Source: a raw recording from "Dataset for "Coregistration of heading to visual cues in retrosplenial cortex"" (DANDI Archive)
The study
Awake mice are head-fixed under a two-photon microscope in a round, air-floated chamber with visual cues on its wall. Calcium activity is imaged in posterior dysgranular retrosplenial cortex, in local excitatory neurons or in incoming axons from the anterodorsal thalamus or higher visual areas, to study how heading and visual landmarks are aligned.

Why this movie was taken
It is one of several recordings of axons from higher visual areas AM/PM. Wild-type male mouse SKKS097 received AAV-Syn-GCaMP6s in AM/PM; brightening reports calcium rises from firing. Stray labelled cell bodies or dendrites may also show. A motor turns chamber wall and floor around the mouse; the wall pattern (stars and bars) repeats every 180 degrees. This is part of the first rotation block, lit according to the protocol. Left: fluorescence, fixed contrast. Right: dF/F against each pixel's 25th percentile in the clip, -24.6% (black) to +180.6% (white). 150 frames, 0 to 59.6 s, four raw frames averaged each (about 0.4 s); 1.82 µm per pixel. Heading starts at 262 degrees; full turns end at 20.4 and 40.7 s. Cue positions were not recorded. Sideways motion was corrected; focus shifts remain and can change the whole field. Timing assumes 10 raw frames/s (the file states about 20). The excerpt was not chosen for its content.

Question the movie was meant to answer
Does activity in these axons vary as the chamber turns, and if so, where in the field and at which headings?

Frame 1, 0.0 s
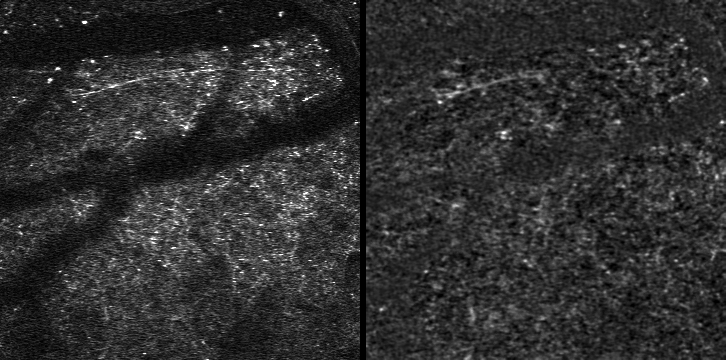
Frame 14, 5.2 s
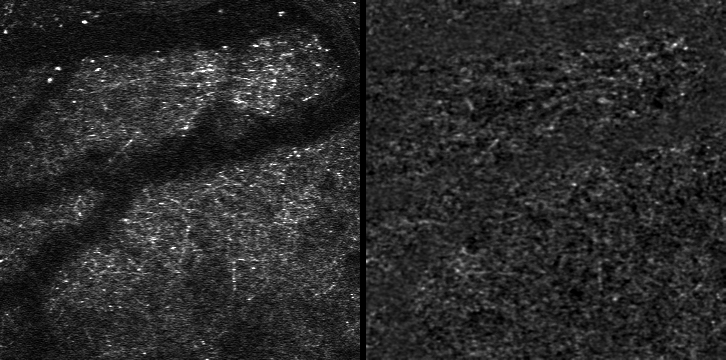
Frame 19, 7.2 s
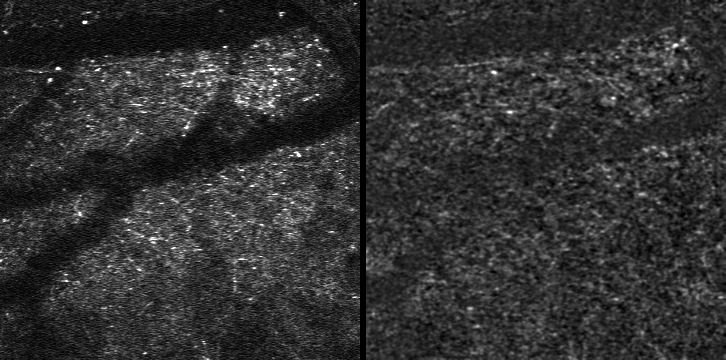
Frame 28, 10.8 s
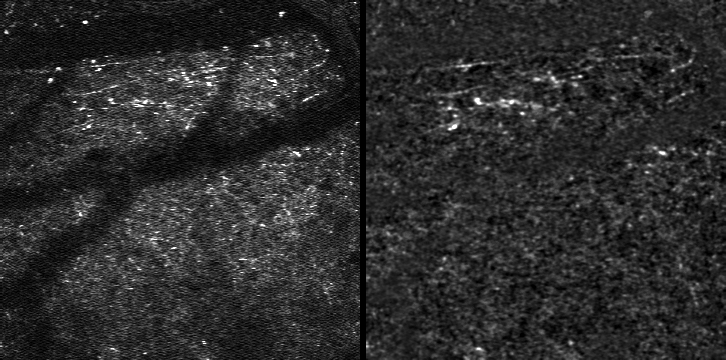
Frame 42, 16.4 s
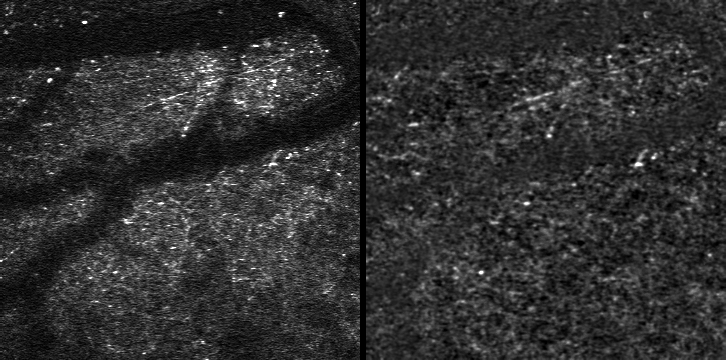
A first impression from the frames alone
One neurite is active at every half turn of a wall that repeats every 180 degrees. Seen: the same curved course is raised near 0, 10.0, 20.4, 30, 41, 50.4 and 59.6 s, which is every half turn available, under different depth states. Known: a pure pattern-following input should respond twice per turn here. Inference: this AM/PM axon carries a signal that does not separate opposite headings, so retrosplenial cortex would need another source to do so. Eye movements, optic flow or a twice-per-turn mechanical cue could give the same period.

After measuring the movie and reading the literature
A visual nerve fibre brightens every half turn
As a chamber whose wall pattern repeats every half turn rotates around a mouse, one fibre in a recording of visual axons brightens at both opposite headings (6 of 6 rises in one minute), which is the twice-per-turn tuning the source paper predicted and reports for these fibres.

What could not be tested comes first. This excerpt has no darkness, no eye tracking, no wall moving without the floor and no non-repeating wall in the same mouse, so the visual cause of the rhythm rests on the source paper. The added focus test was mixed.

What is seen is clear. One thin curved fibre in the tissue strip between the two large vessels brightens at half-turn spacing in 6 of 6 rises, at headings alternating between about 70-83 and 240-252 degrees. A two-cycle wave explains 61% of its trace and a one-cycle wave 7%; moving each half turn independently reaches that fit with p=0.0004, and 5 of 5 stretches of the fibre share the timing. None of 176 displaced copies of the curve has half the amplitude.

Could processing have made it? Averaging four raw frames and 0.4 s sampling cannot create a ten-second rhythm, and the trace uses the fluorescence panel, not the percentile-based change panel. The excerpt limits the count to under three turns. The clock assumes 10 frames per second where the file says 20; the half-turn match holds only if the headings share the clip's clock. A file name giving 3 rpm and the 20.4 s turns agree with 10 per second. Focus drift remains possible: tissue elsewhere predicts the trace (r=0.78), and five components of the far field remove the rhythm. Against that, the darkest vessel pixels and a focus template carry no rhythm, and for 29 of 29 bright frames the best-matching dim frame is at least 20 units dimmer. I read the far-field prediction as other tuned axons, an inference.

In 4 of 4 symmetric-wall movies, from two mice, 4.5 to 11.5% of the more variable pixels follow two cycles per turn; in 2 of 2 movies of another mouse, whose wall is not described as repeating, 0.06 and 0.54% do. Wall and mouse are confounded there. Phases within each symmetric-wall movie are spread, which speaks against one common jolt. The fibre itself was not refound in the animal's other movie.

The best explanation is a visual-area axon responding to a feature that passes twice per turn. The source paper designed the wall for this, reports it in the light and its loss in the dark, and draws the same conclusion about opposite headings. Related tuning is known in rat cells.

An apparent difference between the two responses rests on five events with p=0.10 and is not claimed. The finding is real as a pattern, its reading is the published one, and little is new.

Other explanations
1. Focus or brain motion twice per turn, about 7%. For: tissue elsewhere predicts the trace (r=0.78) and 5 components remove the rhythm; global 2-cycle R2 is 0.08. Against: dark-vessel and focus proxies do not follow it, matched-focus dim frames exist for 29 of 29 bright frames, displaced curves have smaller amplitude.
2. Twice-per-turn mechanical, floor or arousal event, about 5%. For: wall and floor turn together. Against: phases differ across the field; near absence in the two other-wall movies, though from another mouse; the paper's loss of tuning in the dark.
3. Pattern-paced eye movement or optic flow, about 7%. Not testable here; it would still be visually paced.
4. Chance rhythm or two overlapping fibres each firing once per turn, about 1%. Against: 5 of 5 segments share timing, p=0.0004.

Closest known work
PMC10082791 (opened) is the nearest: same data set, axon type, wall and result. Nothing is left as new except this one fibre's trace.
PMC11399390 (opened): rat postrhinal and retrosplenial head-direction cells become bidirectional with two opposite identical landmarks, with unequal modulation by the two. It differs in recording cells, not visual axons, in freely moving rats.
PMC9761682 (opened): rat retrosplenial cells mirror two- and fourfold environment symmetry, and the symmetric pattern persisted in the dark, unlike the visual axons.
PMC6055052 and PMC7438634 (abstracts only): a model of bidirectional retrosplenial cells, and visual responses of retrosplenial neurons.

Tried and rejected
Circular shifting of the whole trace is uninformative for a periodic signal (null median 0.60), so half turns were rolled separately. Component regression cannot separate focus from shared tuning: components of the lower field alone also remove the rhythm. The matched-frame test in a check is lenient, since there are more dim than bright frames to match. Registration in a check failed on a library argument and was replaced in a check. The same fibre was not found in 16005703. ROIs in a check were selected on the two-cycle score, so their flip scores are circular and only the field-level comparison in a check is used.

